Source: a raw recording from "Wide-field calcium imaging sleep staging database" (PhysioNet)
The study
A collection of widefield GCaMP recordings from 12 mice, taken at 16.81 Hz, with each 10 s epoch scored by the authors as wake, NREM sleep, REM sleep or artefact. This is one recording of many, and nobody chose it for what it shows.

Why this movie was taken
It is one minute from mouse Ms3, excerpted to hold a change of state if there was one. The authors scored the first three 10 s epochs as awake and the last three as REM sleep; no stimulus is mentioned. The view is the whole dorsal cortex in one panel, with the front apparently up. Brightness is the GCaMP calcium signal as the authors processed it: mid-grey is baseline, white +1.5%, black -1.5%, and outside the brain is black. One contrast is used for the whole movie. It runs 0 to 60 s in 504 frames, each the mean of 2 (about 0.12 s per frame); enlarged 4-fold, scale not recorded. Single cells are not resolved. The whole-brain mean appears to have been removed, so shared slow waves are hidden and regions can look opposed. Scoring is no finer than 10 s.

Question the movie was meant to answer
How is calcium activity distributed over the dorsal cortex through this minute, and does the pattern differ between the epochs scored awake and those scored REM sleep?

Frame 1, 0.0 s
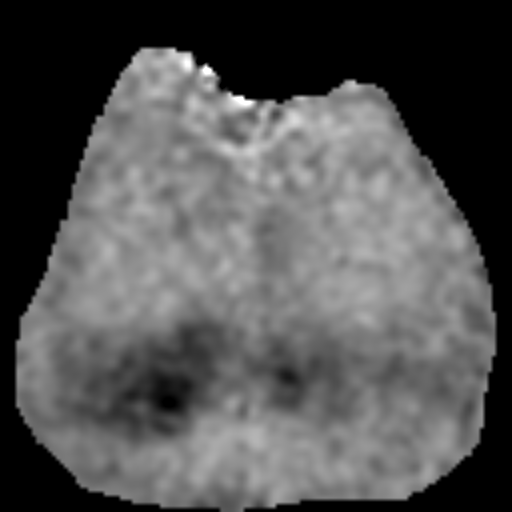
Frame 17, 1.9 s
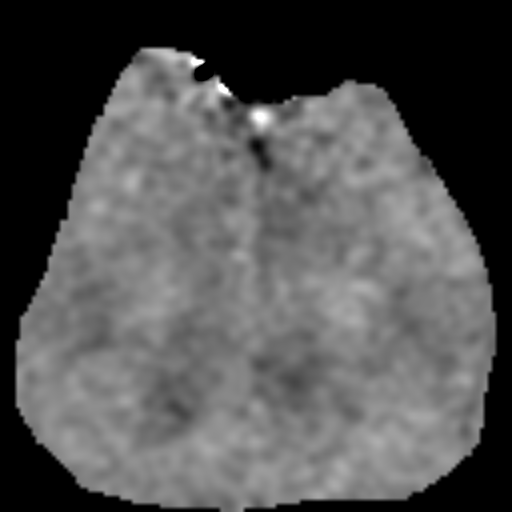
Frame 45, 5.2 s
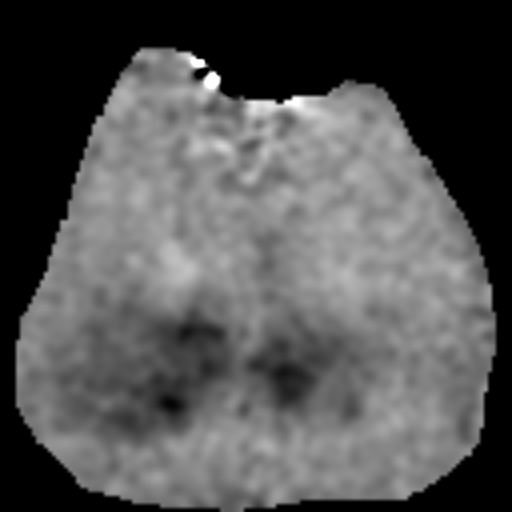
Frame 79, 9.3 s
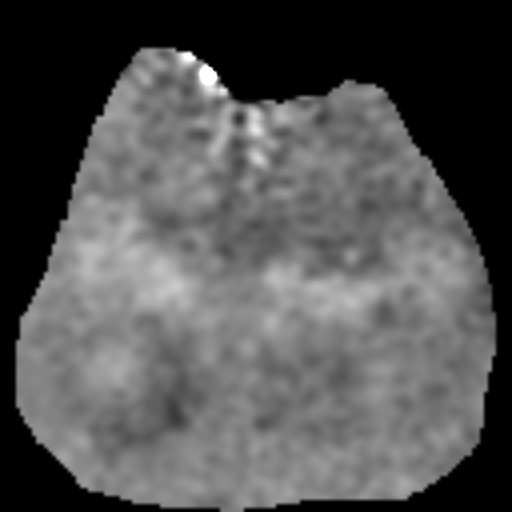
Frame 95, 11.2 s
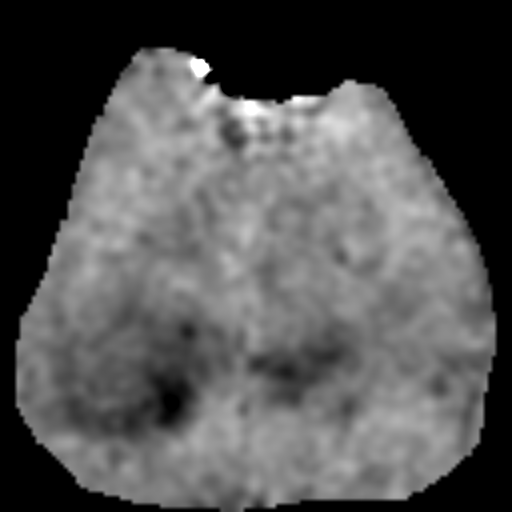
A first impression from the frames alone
The foci that dip deepest in wake-scored time become the brightest foci late in REM-scored time, and the pair is not mirror-symmetric. Seen: in the hemisphere with the wider lulls, the darkest point at 0.0, 1.7, 11.2 and 13.6 s lies, by eye, almost exactly where the brightest point lies at 54.6 and 58.1 s. In the other hemisphere the medial wake focus also lies close to the bright patch of 53.9-58.1 s. The two foci are not homotopic: one is farther lateral and more posterior, the other closer to the midline. The notes describe lulls and patches separately and do not say that the same sites reverse sign. Inference: these may be fixed hubs where state-dependent drive is read out most strongly, so the transition would reverse sign at fixed nodes instead of recruiting new ones. Alternatives: local hot spots of GCaMP expression, low baseline fluorescence or a vessel window could exaggerate changes of either sign, and head tilt or unequal expression could explain the asymmetry.

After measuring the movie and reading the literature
Same two spots: dimmest awake, brightest late in REM
In two recordings of one mouse, two small spots at the back of the cortex are dimmest when it is scored awake and among the brightest late in REM sleep, but measuring each point against its own average can create such a match by itself, so it probably shows a known swing in posterior activity and not special hubs.

What cannot be tested comes first: without raw fluorescence, reflectance or an atlas, neither cause nor cortical area is established, and the dataset's own paper was not available.

The sighting is real. On the native grid the left wake minimum and late maximum are at (101,42) and (100,42), the right at (93,71) and (94,72); bootstrapped separation is about 1 pixel [22]. It holds in 2 of 2 Ms3 movies containing both states: in fc7, wake minima are (100,42) and (95,72) and last-REM maxima (101,44) and (96,72) [16]. It fails in the only other mouse with both states, Ms7 [22]. The claim is therefore one mouse, two movies.

The timing does not fit a switch at the scored transition. In the main movie the foci cross zero near 41-42 s and rise steeply near 53 s [17], about 23 s into REM-scored time; between 30 and 52 s other sites are usually brightest [11]. In fc7 they turn positive during NREM [16,30], and in 2 of 3 REM epochs the left maximum is 20 pixels away [16]. "Fixed nodes instead of recruiting new ones" is too strong.

The likeliest account is ordinary: sites with the largest swing in one posterior mode, displayed against each pixel's own mean. Processing alone can produce the match. Splitting frames by the posterior component, without labels, dark and bright extremes coincide in 3 of 12 movie-hemispheres as supplied, but in 7 of 12 after re-zeroing each pixel to its minute mean; the right focus then appears even in fc1, which has no REM [30]. Whole-brain mean removal may add opposition between regions; removing it again changes nothing [30], but the original step cannot be undone.

Some measurements oppose a single mode. Components within each half of wake, and within 52-60 s, peak away from the left focus [17], and fine-scale maps anticorrelate only at -0.25 [11].

Local gain may contribute: dividing by variability cuts focus contrast 10-45% and moves 4 of 12 peaks by more than 4 pixels, though the foci remain in the top 7% [27]. Residual blood signal also remains open: REM blood volume rises from retrosplenial cortex [25], and fc7 shows vessel-like patterns [12].

The asymmetry is seen (about 17 versus 12 pixels from the visible midline), but the midline slants and mirror fits disagree [22,27].

Wang et al. (PMC9653484, passages opened) report occipital and retrosplenial elevation in REM and a predominance of the opposing pattern in wake [21,28]. Only the pixel-level coincidence in one mouse is left as new. Verdict: observation confirmed; fixed sites supported in Ms3, hubs untested and unlikely; low interest.

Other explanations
1. Optical or expression gain hot spots (about 20% as main cause, plausible contributor). For: same pixels for both signs in two recordings, and seen again in re-zeroed fc1 [30]; band-limited variability at the foci in fc9 mostly in the 86th-100th percentile [16]; division by variability cuts contrast 10-45% and shifts 4 of 12 peaks by more than 4 px [27]. Against: foci remain at the 93rd-99.6th percentile after division [27]; local noise, a rough proxy for dim baseline, does not mark them (63rd and 44th percentile) [16]; in fc1 the right focus is often not a high-variance pixel (9th-81st percentile; left 34th-97th) [16].

2. Residual haemodynamics (about 18%). For: REM blood volume rises strongly, starting in retrosplenial cortex [25]; fc7 shows branching, ring-shaped vessel-like patterns [12]; the right wake focus looks streaked [17]. Against: foci share 0.5-3 Hz signal (r 0.71 in fc9, but only 0.43-0.50 in fc7 and fc1) [16], rise fast near 53 s, and late foci are broad [17]. Untested: no reflectance channel.

3. Special state-driven hubs (about 5%). For: foci survive normalisation. Against: not the brightest sites for most of 30-52 s [11]; left not so in 2 of 3 REM epochs of fc7 [16]; positive already in NREM in fc7 [16,30]; absent in Ms7 [22]. No test of a hub was possible.

4. Noise, clipping or display (about 2%): bootstrap and repeat argue against [22,16].

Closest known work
Nearest: PMC9653484 (Wang et al. 2022, Nat Commun), passages opened [14,21,28], not whole. Same: mouse widefield calcium, recording-mean baseline, global signal removed; occipital cortex including retrosplenial and visual areas is elevated in REM; the opposing pattern predominates in wake (REM-like to opponent 23:1 in REM, 1:3.2 in wake; the Fig. 5 caption describes these maps). Different, and all that is left as new: pixel-level coincidence of wake minima and late-REM maxima at two compact sites in one mouse, which the passages read do not describe.

PMC13408869 (Takahashi et al. 2026), passages opened [25]: REM blood-volume rise starting in retrosplenial cortex; not calcium; a confound.

PMC7758068 (Turner et al. 2020), opened at abstract and introduction [29]: large blood-volume rises in NREM and REM; no foci.

PMC12119086, not opened, abstract only [26]: haemodynamic occlusion contaminates fluorescence; not sleep-specific.

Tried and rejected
Rejected: noise or chance location (bootstrap, area chance) [22]; repeated frames (none exact) [1,11]; misregistration of Ms3 movies (mask overlap > 0.999) [11]; re-removing the brain mean, which leaves the foci unchanged, so a leftover brain mean is not the cause, though the effect of the original removal cannot be undone [30]. Not supported: dim-pixel account by local noise [16,17]; gain-only account by variance division [27]. Not rejected: zero-referencing as the maker of the coincidence (7 of 12 re-zeroed cases) [30]. Inconclusive: mirror fits [22,27]. Excerpting matters: the minute was chosen for a change of state, and averaging the whole REM half hides the right focus [22].

